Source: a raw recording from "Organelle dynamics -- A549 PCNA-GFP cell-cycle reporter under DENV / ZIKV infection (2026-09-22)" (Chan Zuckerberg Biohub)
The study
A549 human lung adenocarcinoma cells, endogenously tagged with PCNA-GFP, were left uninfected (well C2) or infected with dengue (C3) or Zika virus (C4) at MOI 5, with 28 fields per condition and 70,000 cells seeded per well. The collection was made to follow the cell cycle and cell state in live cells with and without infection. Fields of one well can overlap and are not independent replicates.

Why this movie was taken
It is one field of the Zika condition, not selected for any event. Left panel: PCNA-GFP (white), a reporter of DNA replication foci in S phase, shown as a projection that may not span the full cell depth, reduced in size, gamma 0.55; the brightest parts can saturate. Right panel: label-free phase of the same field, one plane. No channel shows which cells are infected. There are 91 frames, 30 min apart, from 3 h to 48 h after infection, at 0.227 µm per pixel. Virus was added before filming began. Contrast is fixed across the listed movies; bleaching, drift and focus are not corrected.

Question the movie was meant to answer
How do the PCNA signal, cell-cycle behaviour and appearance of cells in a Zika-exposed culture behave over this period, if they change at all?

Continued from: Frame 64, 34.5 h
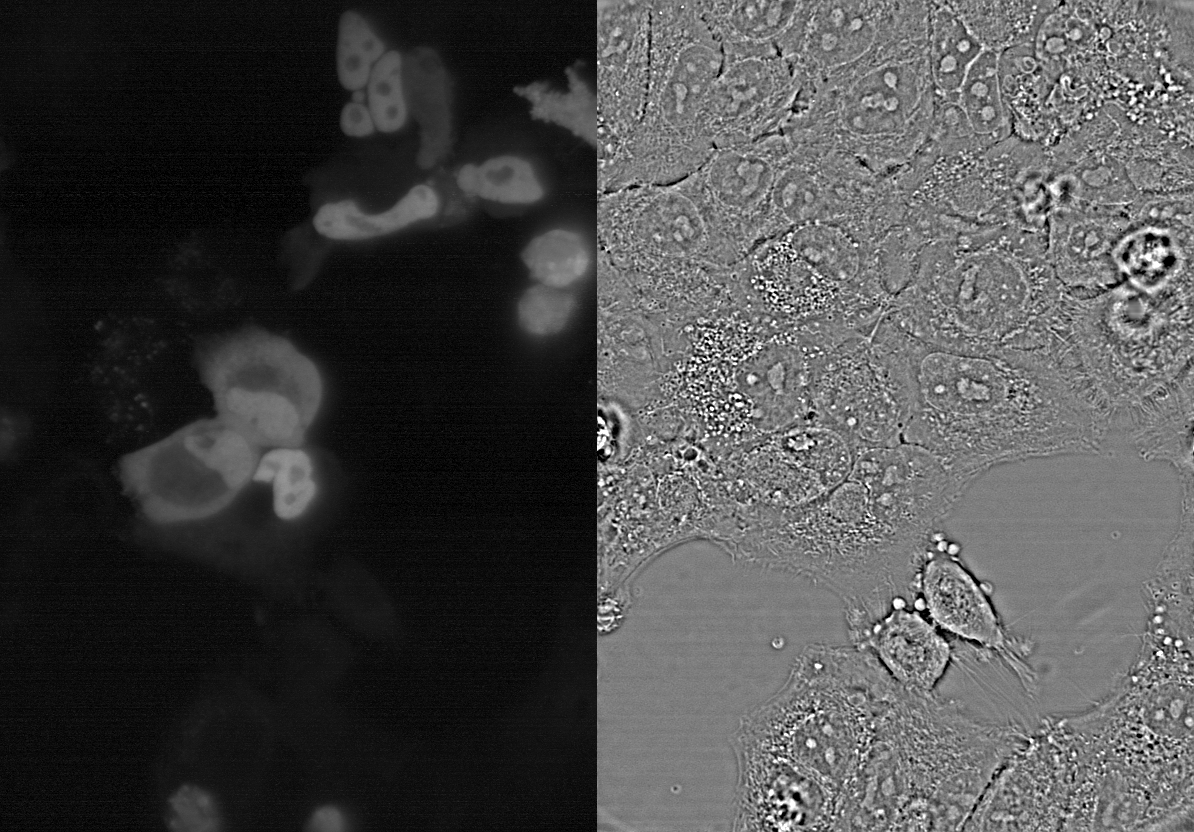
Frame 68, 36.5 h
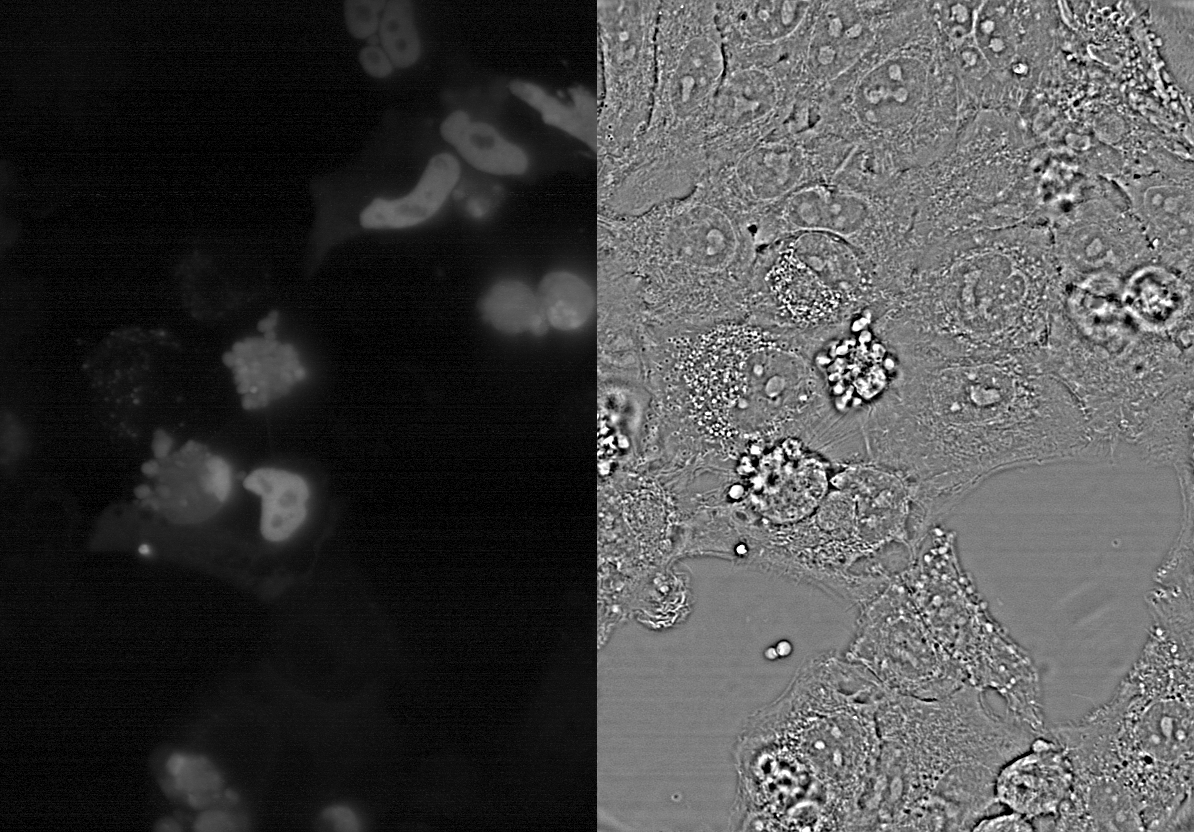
Both sisters of the slow-import pair now die, within about half an hour of each other and 16 hours after their mother divided. The upper sister is spread at 35.5 h, retracts and blebs by 36 h while its PCNA-poor zone is still visible, and is a shrunken cluster of blebs at 36.5 h. The lower-left sister is intact at 36 h, but by 36.5 h it is a blebbing sphere with PCNA brightest at one side. This collapse fits apoptosis. After the edge cell's daughters, this is the second sister pair to die close together. Death times of newly born sisters also correlate in drug-treated cells, and the match fades with time (PMC4461398), as expected if they inherit similar protein levels; an infection inherited from the mother could also explain it. PCNA-poor zones preceded all four deaths, strengthening their link with death but not proving a Zika effect.

Their neighbour keeps a smooth, bent nucleus, and no survivor shows replication foci. The two blebbing bodies between the gaps flatten from 35 h, which supports division. The refractile bodies at the lower edge stay compact. At the lower edge, another cell rounds by 36 h and blebs at 36.5 h; division or death remains possible.

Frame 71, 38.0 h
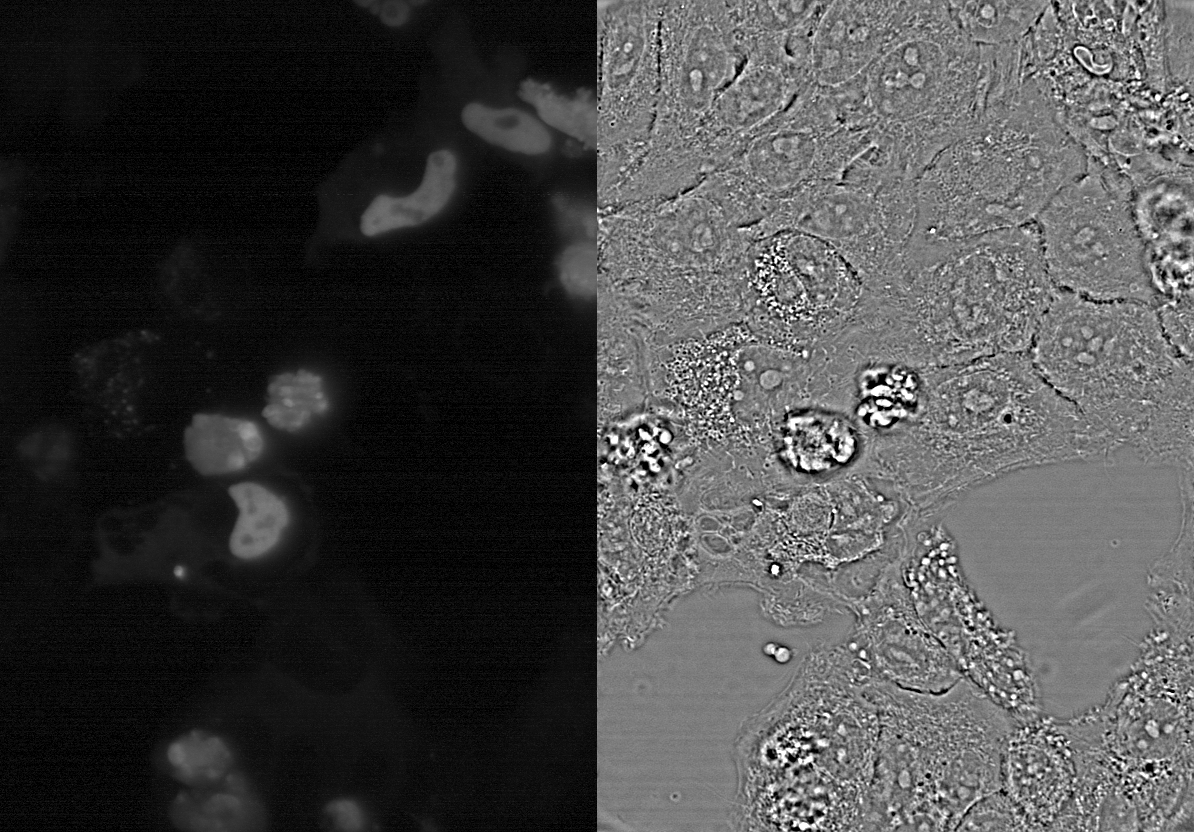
Death of the two sisters is now secure, because neither divides nor respreads. Both are still blebbing at 37.5 h and by 38 h are compact, refractile bodies lying almost side by side. In the lower-left one, PCNA collects in separate bright bodies along one side, probably fragments of the condensed nucleus. Both still hold much PCNA-GFP, so their membranes have probably not fully ruptured.

The remains of the first dying cell become dim and scattered by 37 h and are gone by 37.5 h, through detachment or breakdown, while neighbours stay flat and joined. At the upper field edge, the elongated PCNA-positive cell turns ragged and granular by 38 h, possibly another death starting.

The sisters' surviving neighbour keeps a smooth, indented nucleus, but rounded PCNA-poor pockets become clearer in its cytoplasm; vacuoles or remodelled ER could both exclude the clamp. The lower-edge cell flattens from 37 h, favouring division over death, though I cannot distinguish two daughters. No surviving nucleus shows replication foci.

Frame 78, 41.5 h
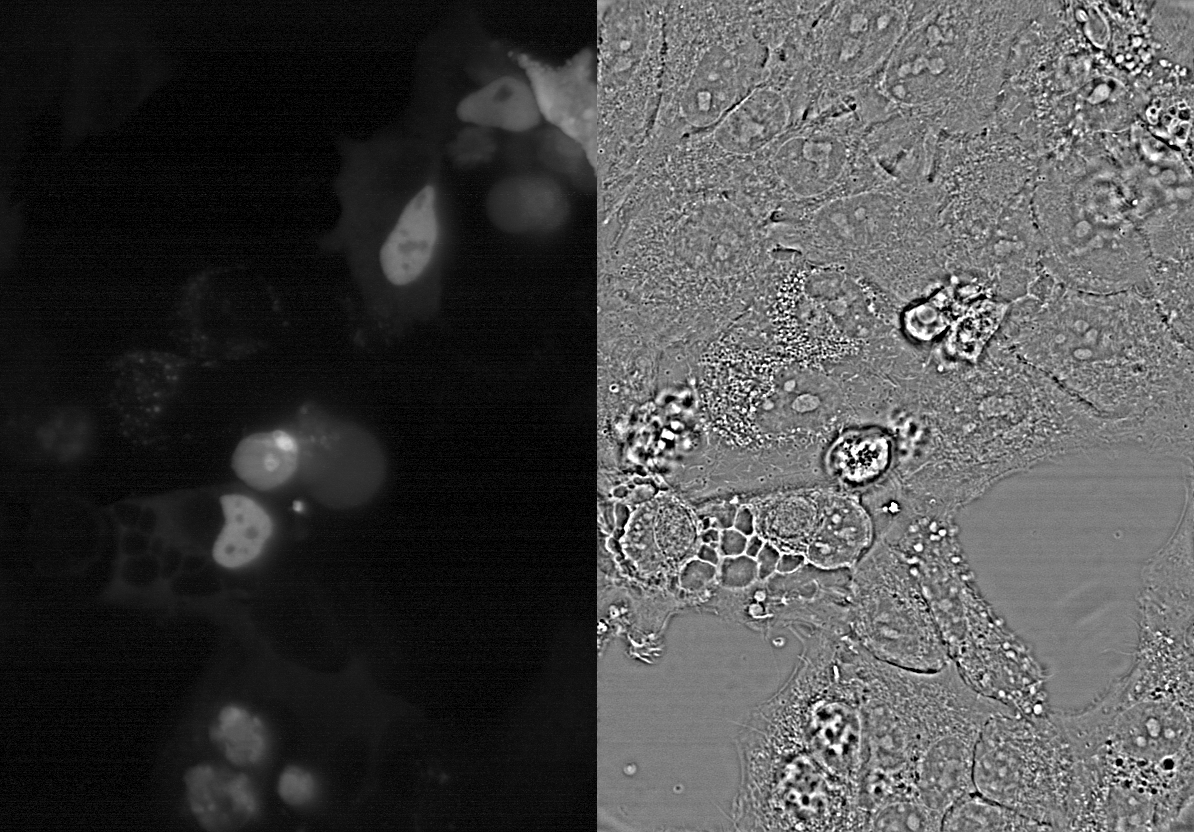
Severe vacuolation now overtakes the dead sisters' surviving neighbour. The small PCNA-poor pockets in its cytoplasm enlarge by 39 h and by 40 h form a foam of large, sharply bounded compartments, which exclude the clamp and leave thin cytoplasmic walls. A cell beside it, with little PCNA-GFP, also has vacuoles around its nucleus. In other cells, Zika causes massive ER-derived vacuoles and paraptosis-like death; swollen endosomes remain possible here. The PCNA-positive nucleus stays smooth and bent, so this cell is still intact.

The upper dead sister progresses to probable secondary necrosis: by 41 h its shrunken body dims as a large, faintly PCNA-filled balloon appears beside it, consistent with failing membrane integrity. A dying body at the field edge balloons similarly by 41.5 h. A cell without visible PCNA-GFP collapses at 40.5 h into refractile, blebbing lobes, so death or mitosis is possible.

The upper bent nucleus straightens into a teardrop, showing that it remains deformable. No surviving nucleus shows replication foci.

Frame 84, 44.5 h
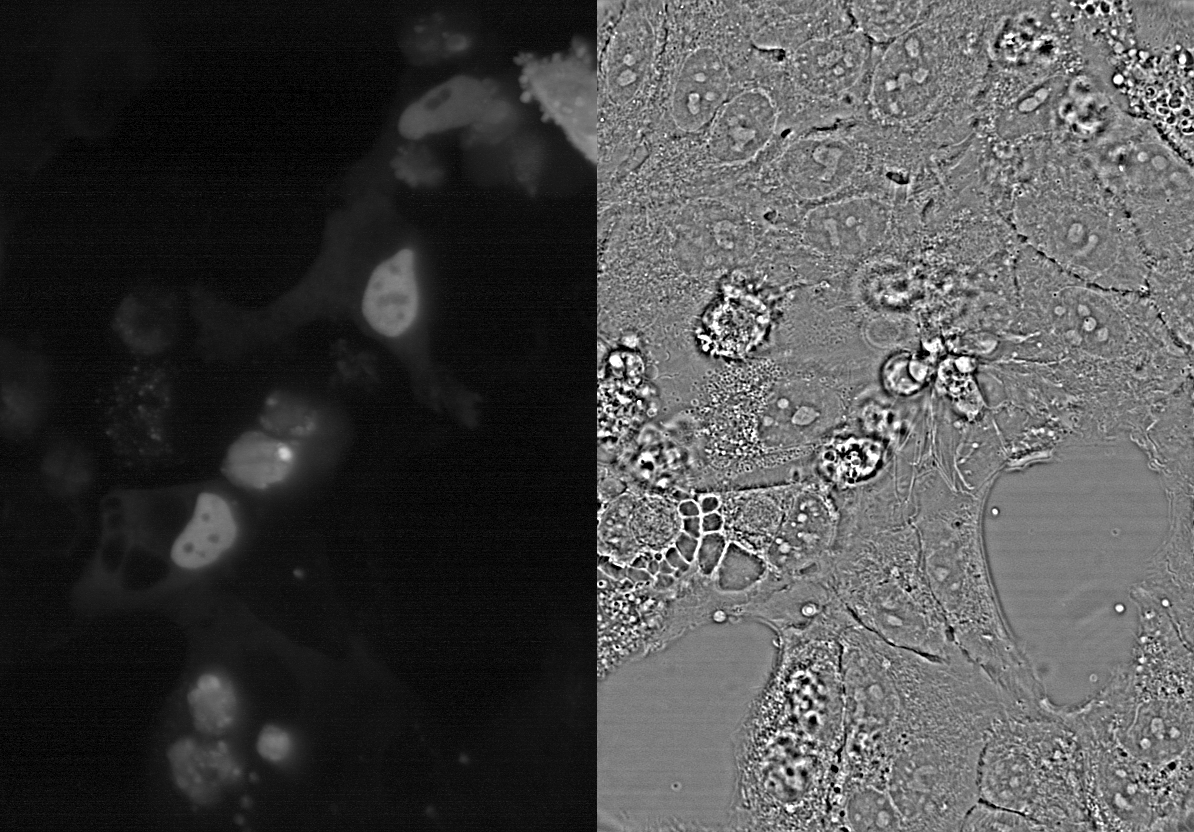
Death continues, but severe vacuolation does not kill at once. The vacuolated cell keeps a smooth PCNA-positive nucleus and stays spread, while its foam shrinks to fewer compartments by 44.5 h. Fusion or emptying of vacuoles could explain this; overlap with its vacuolated neighbour makes counting uncertain. If Zika-derived, this vacuolation is not promptly terminal.

The upper cell with the teardrop nucleus is actively migrating or respreading: it sends out a long process from 43 h and another by 44.5 h, so its cytoskeleton still works. Its nucleus remains smooth.

The upper dead sister's PCNA-filled balloon persists to 44 h and largely fades by 44.5 h, as expected if its membrane ruptured and the clamp escaped. The field-edge balloon also fades. At the upper edge, a bright PCNA-positive cell blebs strongly by 44.5 h, possibly beginning to die.

A granular cell retracts at 44 h and rounds by 44.5 h; another near the gap contracts into blebbing bodies on retraction fibres. Death or mitosis remains possible for both. No intact nucleus shows replication foci.

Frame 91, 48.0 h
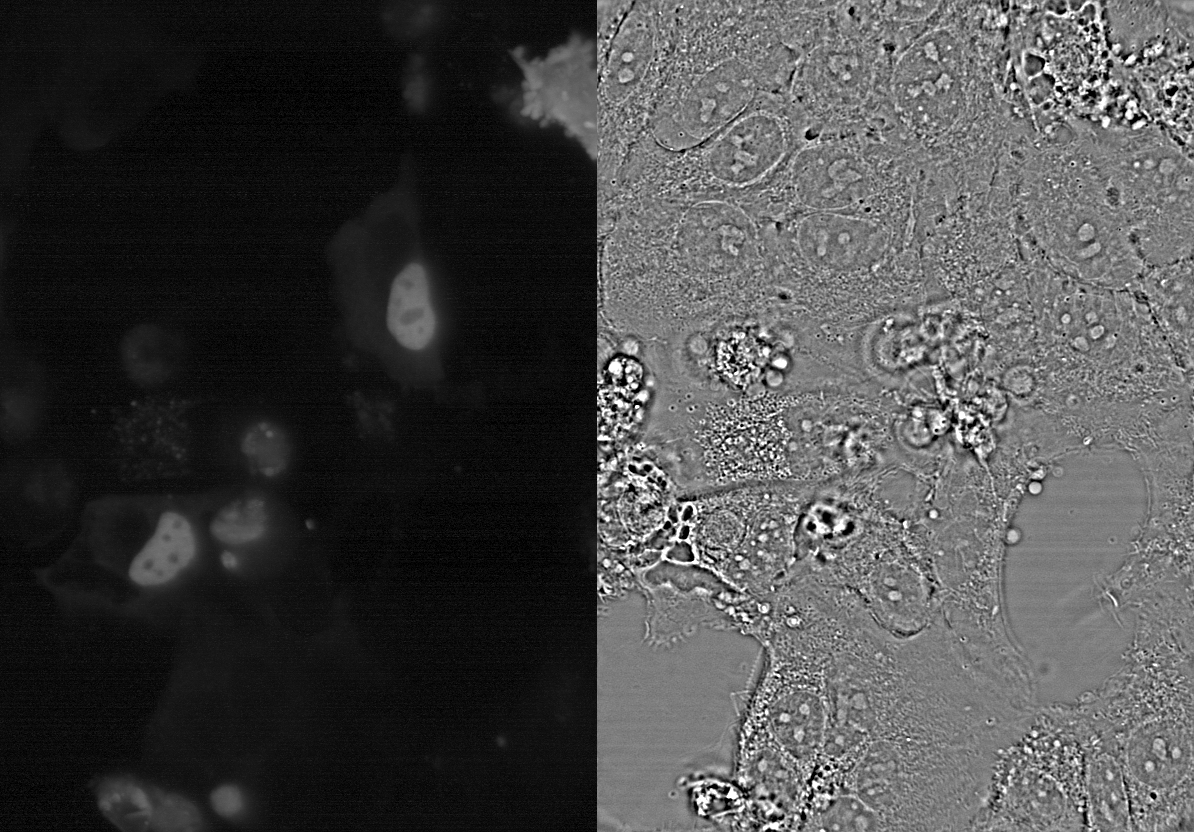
The cells already dying go further, while the two clearest PCNA-positive survivors stay alive but do not replicate. The lower-left dead sister is compact at 45.5 h, puts out a faint PCNA-filled balloon at 46 h and then dims, probably secondary necrosis about 9.5 hours after collapse, against about 5 hours in its sister. They died together, but their membranes failed at different times. The granular rounded cell and the blebbing bodies by the gap remain refractile clusters without respreading, which now favours death. The upper-edge cell still blebs and looks coarsely vacuolated; its fate is open.

The two survivors are themselves sisters, born at about 10 h, so both have gone 38 hours without visible replication. The vacuolated one keeps fewer compartments and spreads a ruffled edge into the gap, so its vacuolation is survivable and perhaps partly reversible. The teardrop-nucleus cell thins and withdraws its long process by 47 h, ending more compact.

Many cells without visible PCNA-GFP remain flat and intact. Refractile, collapsed material covers about 7% of this field, up from under 1% at 3 h, against roughly 2 to 4% in three uninfected fields. Excess death therefore goes with Zika exposure, although infection labels are missing and only one well per condition was compared.

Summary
PCNA marks cell-cycle position in these A549 cells: it gathers at replication sites in S phase, spreads evenly in G1 and G2, and mixes into the cytoplasm at mitosis. From 3 to about 20 h the cycle ran to completion. Nuclei passed from fine to coarse foci, cleared them, spent roughly 1 to 2.5 h in G2 and divided, with PCNA-positive divisions around 10, 16 and 20 to 21 h. Two complete S phases lasted about 12 and 13.5 h. One unlabelled pair blebbed for some 20 h after division and then spread normally. The PCNA-positive daughters kept smooth PCNA in often lobed or bent nuclei, probably in prolonged G1 or quiescence. Some developed PCNA-poor zones beside the nucleus. PCNA-positive cells began to collapse at 28 h; one sister pair died at 30 and 32 h and another at 36 to 36.5 h, and some bodies later ballooned and faded. Another cell vacuolated heavily from 39 h but survived. Cells without visible PCNA-GFP still divided at about 35 h, and many remained flat and intact at 48 h.

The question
The movie shows clear change within this Zika-exposed field. Replication foci are plain at 3 and 13 h and absent from intact PCNA-positive nuclei at 23, 34.5 and 48 h; PCNA-poor zones are evident by 34.5 h and rounded or ballooned remains by 48 h. Comparison with companion fields separates these changes. Death is the best candidate for a Zika effect: at 43 h refractile, collapsed material covered 7 to 8% of three Zika fields and 2 to 3% of three uninfected ones. Loss of S phase is not general, because other Zika fields still show foci at 33 to 47 h. Lobed nuclei and daughters that stay smooth for 20 h or more also occur without virus, and uninfected S phases are as long. Mitosis is not blocked. Infected cells are unmarked, each condition is one well, and few PCNA-positive cells could be followed, so cause is not shown. Falling PCNA-GFP brightness alone is unreliable, because bleaching and focus are uncorrected.

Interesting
Sisters tended to share fate. Two pairs died within two hours and half an hour of each other, and the two clearest survivors are also sisters, born at 10 h; one pair split, with one cell dying at 28 h and the other probably living on to at least 47 h. In drug-treated cells, newly born sisters also die at correlated times (PMC4461398). Infection or a death-prone state inherited from the mother could explain this. I am fairly sure of the lineages, not of the cause. Tracking many sister pairs with a caspase reporter, then staining for viral antigen, would test it.

Both pairs that died together had crescent or displaced nuclei beside PCNA-poor zones and kept much PCNA in the cytoplasm: in one pair nuclear PCNA was only two to three times cytoplasmic six hours after division, against about eight in the surviving sisters. In Zika-infected A549 cells, replication vesicles and modified ER cluster on one side of the nucleus (PMC13288479), which would look like this. The sequence is clear, the identity of the zone speculative. An ER marker, an import reporter and NS3 or E staining would test it.

The oldest daughters made no foci for 38 h, whereas some uninfected daughters resumed replication after 10 to 11 h. This could mean quiescence through infection, crowding, light damage or the tag. EdU, p21 and viral-antigen staining, with mock and reduced-light controls, would distinguish them.

